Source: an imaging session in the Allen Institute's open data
# When a mouse stops working, inhibition in its visual cortex changes hands but keeps the picture

About 35 minutes into an early training session, a mouse stopped walking and all but stopped answering its task. Averaged together, the inhibitory neurons of its primary visual cortex hardly registered the event. The average concealed an exchange. Half of the cells grew quieter. Another fifth, mostly near the cortical surface, became far more active, though only after the animal had been still for some 15 to 20 seconds. A rhythm of about four cycles per second arrived with them.

Throughout, the same population kept reporting what was on the screen. The stimulus was a motionless striped pattern, to which responses might be expected to fade away. Instead, many interneurons distinguished two patterns of the same orientation, and were still doing so ten seconds later.

## The circuit and the experiment

Cortical interneurons release GABA and control when, and in which part of the cell, excitatory neurons can respond. Parvalbumin cells mainly inhibit cell bodies, somatostatin cells inhibit dendrites, and VIP cells mainly inhibit other interneurons. Neurogliaform cells, common in layer 1, spread slow inhibition among the uppermost dendrites. In this adult female mouse the calcium indicator jGCaMP8s was targeted to all inhibitory classes. The recording therefore compares them side by side but cannot name any cell's type.

A two-photon microscope followed a 400 µm square of cortex at eight depths from 38 to 304 µm, spanning roughly layer 1 to the bottom of layer 2/3, nearly 11 times per second. Counting cells that appeared in two planes only once, and leaving out the faintest, gave 449 interneurons. Activity is given as ΔF/F, the percentage by which a cell's fluorescence exceeds its baseline. Differences are given in percentage points.

The head-fixed mouse stood on a wheel and watched a grating. Typically every nine seconds the grating switched between vertical and horizontal, with no blank between, and a lick within a second earned water. There were 350 changes among four gratings, and 22 came with free water, mostly after ten misses in a row. Each orientation came in two versions, here called A and B, half a turn apart. Only the angles were recorded, but in the standard protocol the grating is stationary with an edge at the screen's centre (Groblewski and colleagues, 2020), so half a turn should swap its light and dark bars.

The mouse was a beginner. In the first 35 minutes, the active period, it answered 60 of 186 scored changes (32%), against 3 of 26 sham changes (12%). Afterwards it answered 5 of 142. "Rest" below means more than 20 seconds without a wheel movement or a lick; no pupil or eye record was available. Rest filled 14 minutes, nearly all after the active period. All measurements come from this one session in one animal.

## A largely superficial minority takes over during long stillness

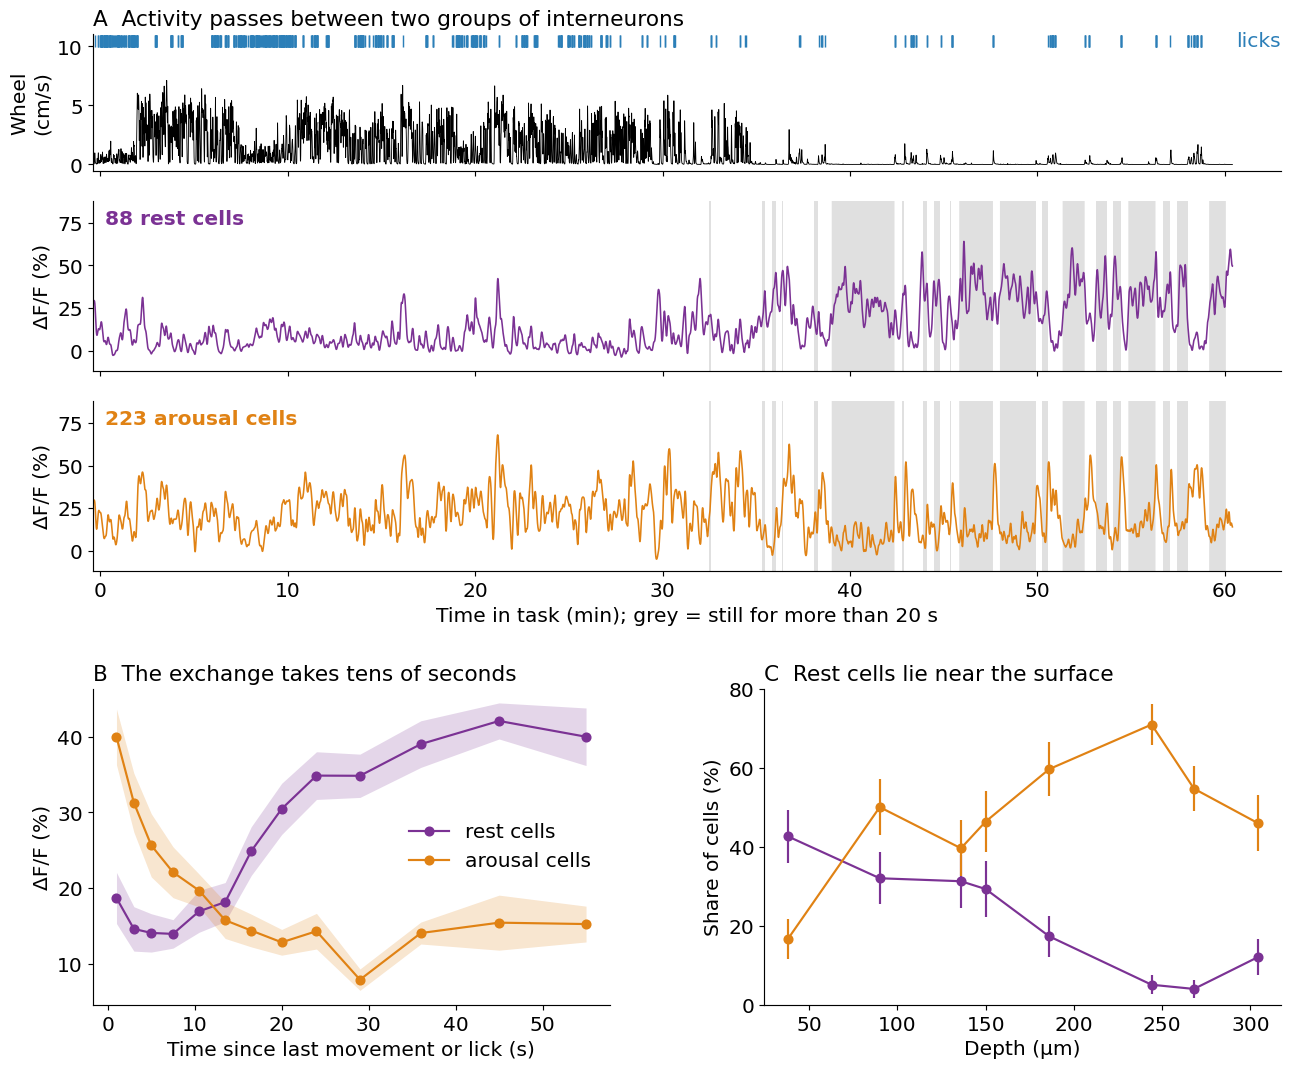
Eighty-eight interneurons (20%) were reliably more active at rest than around the brief rousings that interrupted it, about a third of which followed free water. These "rest cells" averaged 7% ΔF/F in the active period and 33% at rest. Another 223 (50%), called "arousal cells" here, went the opposite way, from 24% to 10%. Much of that fall was the loss of movement, since they averaged 15% in still moments of the active period. The mean of all cells barely moved, from 18% to 17%. The two groups are the ends of a continuum, and need not be two cell types.

Rest cells were concentrated near the surface. They made up 43% of cells at 38 µm, the only depth where they outnumbered arousal cells, about 30% between 90 and 150 µm, and only 5% at 244 and 268 µm.

The two groups kept different time (panel B, measured in pauses other than those used to pick the cells). After the last movement, arousal cells completed half their fall in about five seconds. Rest cells stayed low for about ten seconds, were halfway up at about 18, and levelled off after 30 to 40. They rose in all 17 sufficiently long pauses, on average from 15% to 36%.

Slow drift of the microscope cannot explain this, because the effect reversed. Near the end of the hour, after a free drop, the mouse briefly resumed the task, and rest cells dropped from 37% to 4%, returning to 32% once it stopped. Nor did the signal come from the neuropil, the surrounding mesh of axons and dendrites. Compared with the rousings, 86 of the 88 cell bodies were brighter at rest before any correction, while their surroundings were essentially unchanged.

Movement itself did not switch these cells off. In the active period, 49 of them were modestly excited by wheel movements and only five were suppressed. What they follow seems to be a slower state that builds during stillness.

Other work offers candidates for their identity. Bugeon and colleagues (2022) matched activity to gene expression in this same area. Among the interneurons most active in quiet, oscillating states were a subtype of putative neurogliaform cell and a putative layer 1 VIP type. Parvalbumin basket cells and some somatostatin cells also favoured those states, but the first two better fit the depths found here. A plausible mechanism, untested in this session, is that acetylcholine or noradrenaline ebbs over tens of seconds and releases these cells, directly or by withdrawing drive from the interneurons that inhibit them. If they are neurogliaform cells, rest would shift inhibition towards the upper dendrites, where feedback from other areas arrives.

## A four-per-second rhythm recruits the rest cells

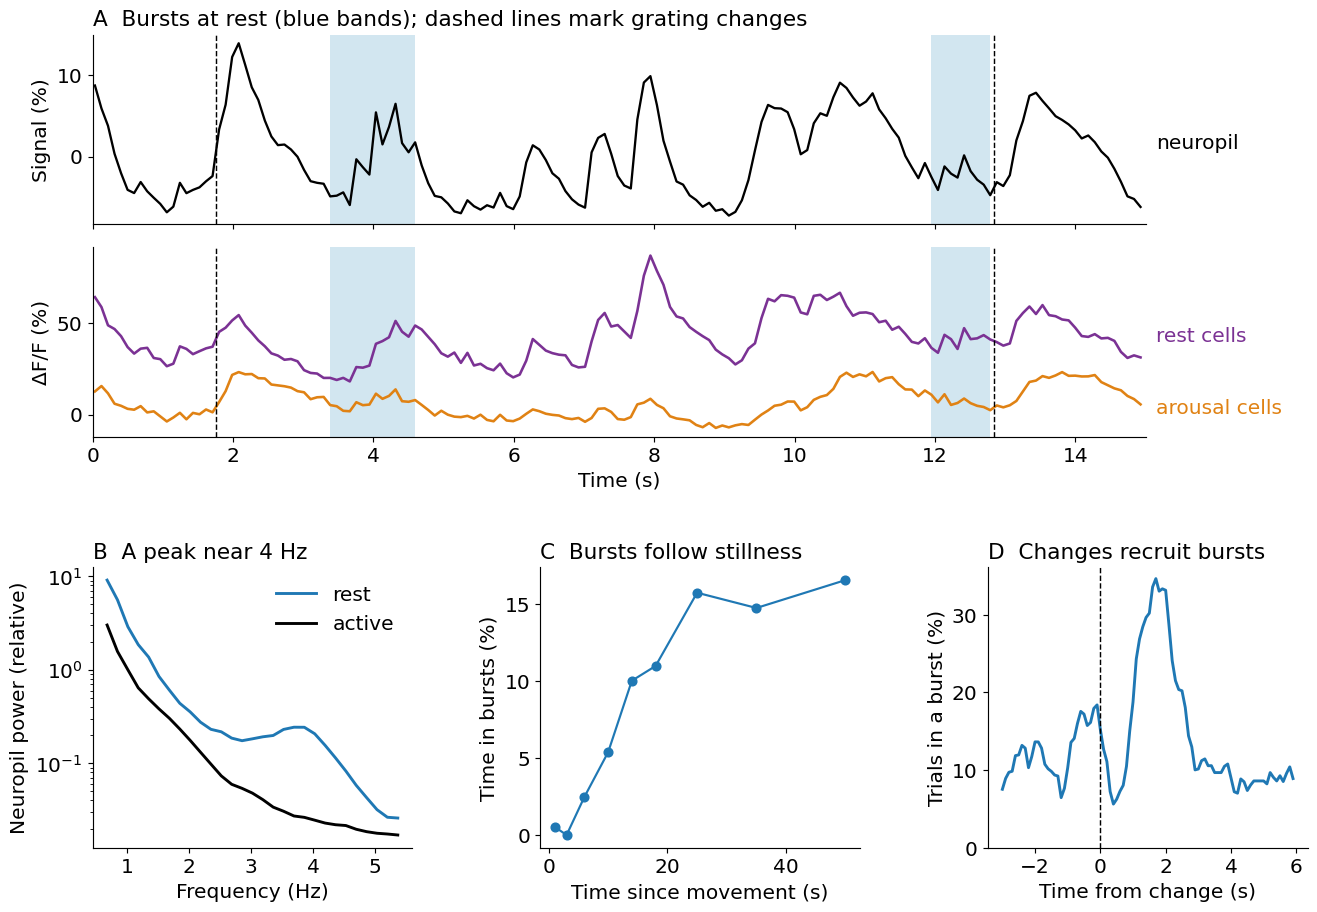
At rest the inhibitory network broke into bursts of oscillation at about 3.8 Hz, each lasting about a second. Neuropil power at that frequency rose ninefold. Bursts stronger than almost anything in the active period came eight times a minute and occupied 15% of resting time. They were almost absent in the first four seconds after a movement and reached their full rate after 20 to 30 seconds, much like the rise of the rest cells.

The rhythm reached all depths, and 355 cells (79%) were measurably locked to it. All but one of them peaked within a quarter cycle of the common phase. That argues against the brain simply rocking with each breath, which should brighten some cells while dimming others. Leftover neuropil signal may inflate the count, but it does not readily explain how unequally cells were recruited. Over a burst, rest cells gained 20 points and arousal cells fewer than 2.

Visual events promoted bursts after a delay. Between 1.2 and 2.2 seconds after a grating change, the resting cortex was in a burst 31% of the time, compared with 14% at random resting moments. The burst followed the visual response as that response died away.

Visually evoked oscillations of 3 to 5 Hz are known in mouse visual cortex, where they reduce neurons' responsiveness (Einstein and colleagues, 2017), and they have been tied to the loop between thalamus and cortex (Nestvogel and McCormick, 2022). The bursts here are probably the same phenomenon. They are not the whole reason that rest cells are active, however. Well away from any detected burst, those cells still averaged 30% ΔF/F. More likely, one underlying state both permits the rhythm and makes these cells easy to excite.

## Interneurons signal where the bars are

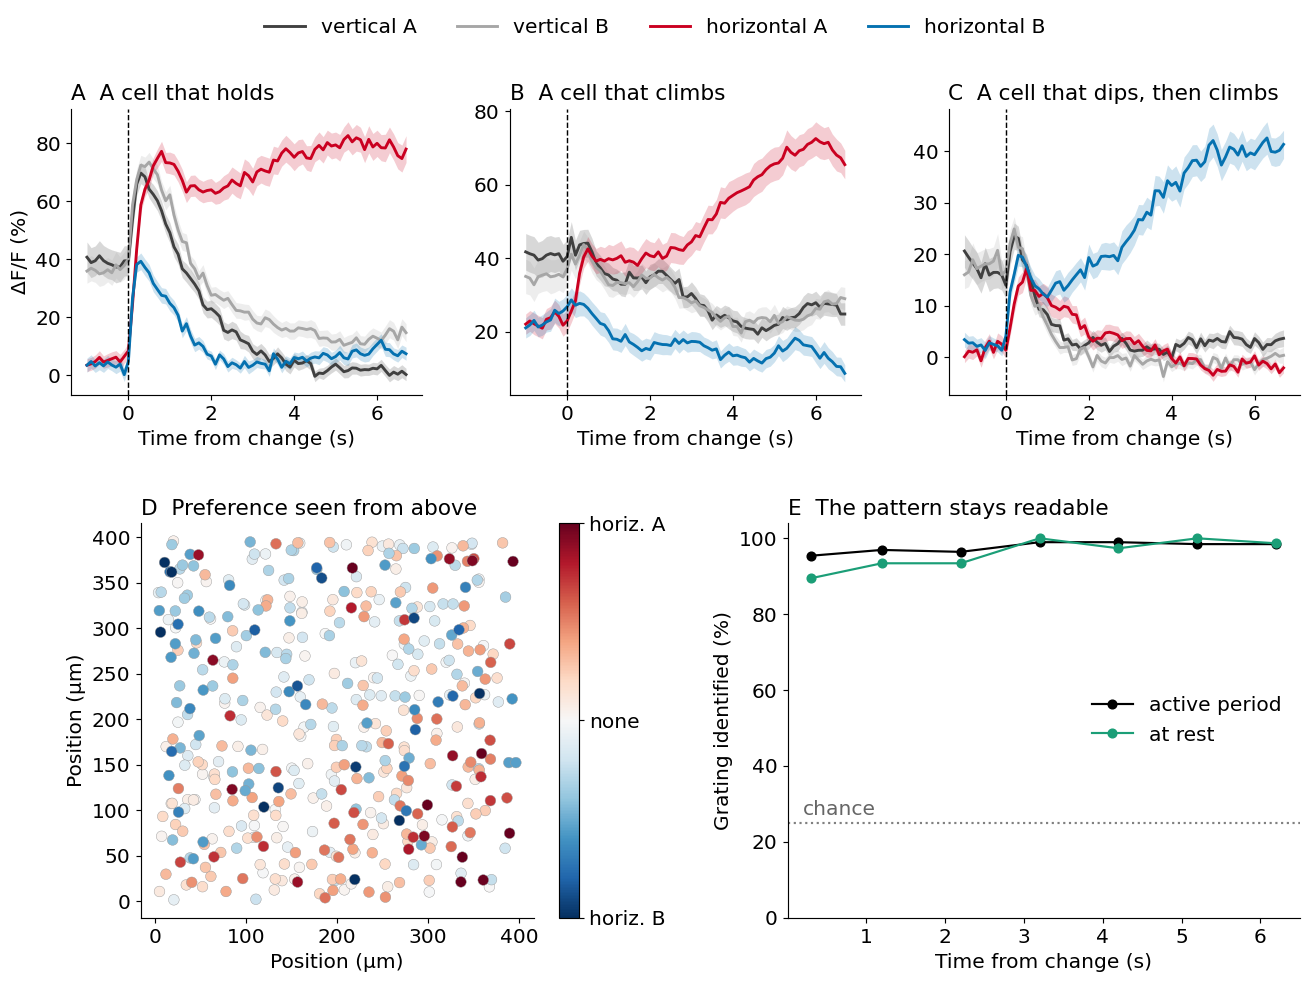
A cell that cared only about orientation would treat the two horizontal gratings alike. Most of these interneurons did not. Between 3.5 and 6.5 seconds after a change, 279 cells (62%) distinguished horizontal A from horizontal B, by a median of 12 points. They split evenly, 135 for A and 144 for B, so the difference vanished from the population average. The two vertical gratings were distinguished by 174 cells (39%). The top row of the figure shows three strong examples. Their traces start at different levels because every horizontal grating followed a vertical one, and the reverse.

Preferences between the horizontal gratings survived the change of state, correlating at 0.83 across cells between the active and later periods. Of the 279 cells, 222 remained selective after allowing for their own neuropil, movement, rest and elapsed time.

Preference also varied with position (panel D). In the quarter of selective cells nearest one corner of the field, 77% preferred A. In the quarter nearest the opposite corner, 21% did. The slope ran the same way at all eight depths. It was a loose arrangement, accounting for 11% of the variation among cells, and neighbours often disagreed.

The likely cause is the cortical map of visual space. Cells on opposite sides of the field look at slightly different parts of the screen, and may simply report whether a light or a dark bar lies there. Interneurons are often described as averaging their excitatory neighbours, which should blur the position of the bars. The disagreement between neighbouring cells could reflect scatter in the map, or more selective sampling. Such selective wiring has been shown for parvalbumin cells, which are most strongly connected with excitatory cells that share their visual preferences (Znamenskiy and colleagues, 2024).

The population also favoured one orientation. During the held grating, 269 cells were more active for horizontal and only 20 for vertical, and mean activity was 21% against 14%. Movement explained little of that gap. One guess is that sideways eye movements, the commonest kind in head-fixed mice, leave horizontal bars in place on the retina while displacing vertical ones. That could account for the weaker distinction between the two vertical gratings, though not obviously for the overall bias.

## The signal for an unchanging pattern persists for seconds

The calcium difference between the two horizontal gratings widened while they stayed on. Across all cells its typical size was about 10 points within the first second and 18 at eight to ten seconds. The cells carrying it partly changed. On trials not used to choose them, cells that were selective late went from about 6 points to 22, whereas cells selective at the start went from 17 to 14. About 110 cells, a quarter of the population, climbed clearly, often after a brief response and a dip. On separate trials they rose from 22% ΔF/F at one to two seconds to 36% at around five to six.

Reward and movement were not needed. Climbing cells identified in the active period also climbed at rest, by 11 points for their preferred grating and by fewer than 3 for its twin.

Much of this growth is probably calcium accumulating during steady firing. The difference in estimated firing was largest in the first second and then held at about half that level. In the climbing cells, estimated firing dipped after its initial peak and then rose by about 40%, mostly by three seconds, without regaining the peak. The safe conclusion is that selective activity persists for ten seconds or more. The recovery may be the decay of a suppression triggered by the change. Alternatively, excitatory synapses onto somatostatin cells are known to strengthen with repeated use.

The population never lost track of the screen (panel E). On held-out trials, its activity identified which of the four gratings was present 95% of the time in the first half second and 99% of the time at six seconds. Chance is 25%, or 50% if the orientation is known. It was correct at twelve seconds on all 56 presentations that lasted long enough. At rest the difference between the horizontal gratings shrank from 17 points to 10, yet the grating was still identified at six seconds on 75 of 76 trials. The resting mouse's cortex was still receiving the pattern, so closed eyes are an unlikely explanation for the rest cells.

## Changes drive deep cells, whether or not the mouse answers

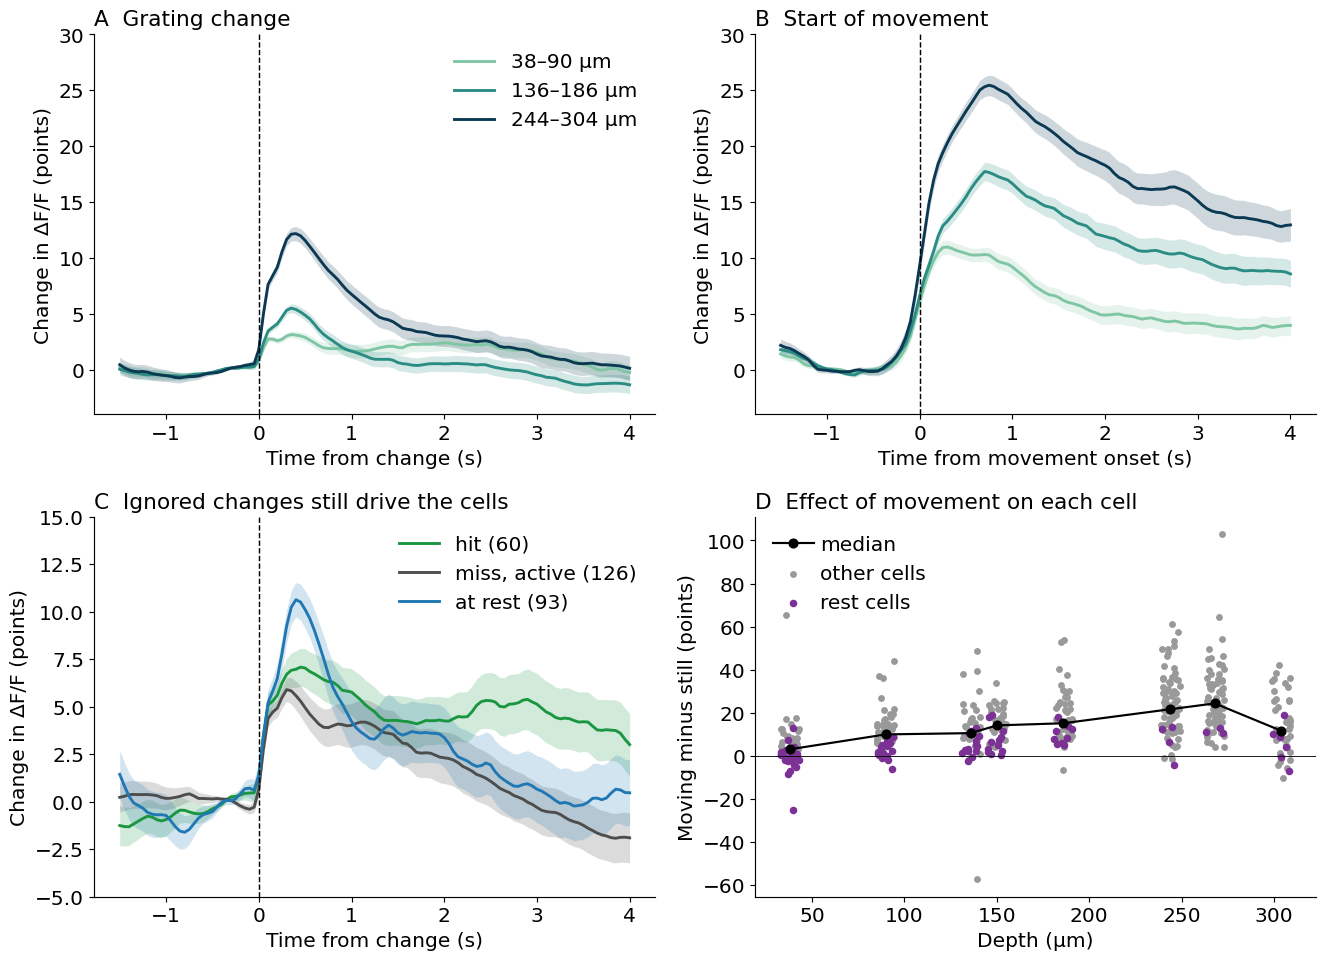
A grating change excited 320 cells (71%) and suppressed 30 (7%). Excitation began within a tenth of a second, peaked at 0.4 seconds and had halved by 1.1 seconds. Sham changes produced no clear response. At 244 to 304 µm, 88% of cells were excited and the median response was 8.5 points. At 38 to 90 µm the figures were 51% and 1.4 points. Of the suppressed cells, 23 lay in the upper 150 µm. This gradient fits the known anatomy, in which visual input ascends from layer 4 while layer 1 receives much of its input from distant regions.

The response said little about the mouse's choice. It averaged 6.4 points when the mouse licked in time (hits) and 4.9 on misses in the active period, a difference within trial-to-trial noise. At rest it was 8.3 points over 93 changes, of which 11 brought free water and the other 82 went unanswered. Interneurons were less active just before hits than before misses, but that difference disappeared after allowing for wheel speed and time in the session.

The wheel suggests that some missed changes were in fact seen. About a second after a miss in the active period, mean speed rose from 2.0 to 3.1 cm/s. When still, the mouse moved within a second of 32 of 37 missed changes, against a third of comparable moments without a change. This beginner's weak performance therefore seems to lie in turning a visual event into a lick, or in wanting to.

Repetition did not wear the response down. It stayed near 5 points through each of the first three ten-minute blocks and near 8 through each of the last three. The step probably reflects the end of walking, because changes that found the mouse still evoked a similar initial response early and late.

## Small movements outweigh the visual event

This mouse never ran fast. It shuffled in bouts typically about a second long, averaging 2.4 cm/s. Even so, movement raised activity in 381 cells (85%) and lowered it in only seven. Starting to move, away from any grating change, lifted the population by 19 points at the peak, against 8 for a change. The effect was graded, with mean activity rising from 8% ΔF/F when the wheel was motionless to 28% at 4 to 6 cm/s.

Movement, too, acted mainly below layer 1. The median gain was 3 points at 38 µm and 24 at 268 µm, falling back to 12 in the deepest plane, which picks up some stray signal from the shallowest. Changes that arrived during movement added only 2.4 points, as though the cells or the indicator had little range left.

Such broad excitation does not fit the simplest disinhibition scheme, in which running activates VIP cells and these silence somatostatin cells. It agrees with reports that running excites VIP, somatostatin and parvalbumin cells together during visual stimulation (Pakan and colleagues, 2016). Arousal signals and increased local excitation probably both contribute, and eye movements accompanying each shuffle could add visual drive.

## Without a stimulus, the cells still rise and fall together

Only 20 seconds without a grating were recorded at each end of the session, so this evidence is thin. In those periods the population's fluctuations had a standard deviation of 10 points, close to the 12 seen during the active task. The average pair of cells correlated at 0.30, against 0.28 with gratings. Pairs that were closely coupled with gratings tended to be coupled without them, the two patterns correlating at 0.57. Even rest cells and arousal cells, opposed over tens of seconds, were positively correlated from second to second, at about 0.2.

This shared activity did not detectably replay visual preferences. Cells favouring the same horizontal grating were no more correlated without a stimulus than cells favouring opposite ones (0.31 for both), although a small excess appeared during the much longer stretches of vertical gratings. When the last grating disappeared, with the mouse at rest, rest cells averaged 51% ΔF/F, higher than in any comparable stretch of rest. Arousal cells rose too, so this single event may be a general response to the altered screen.

Taken together, these interneurons appear to carry three signals at once. A fast common drive moves nearly all of them together. A slow state shifts activity between a large, mostly deeper group and a largely superficial minority. Beneath both, a stable difference between cells reports which pattern is on the screen, whether or not the animal is using it.

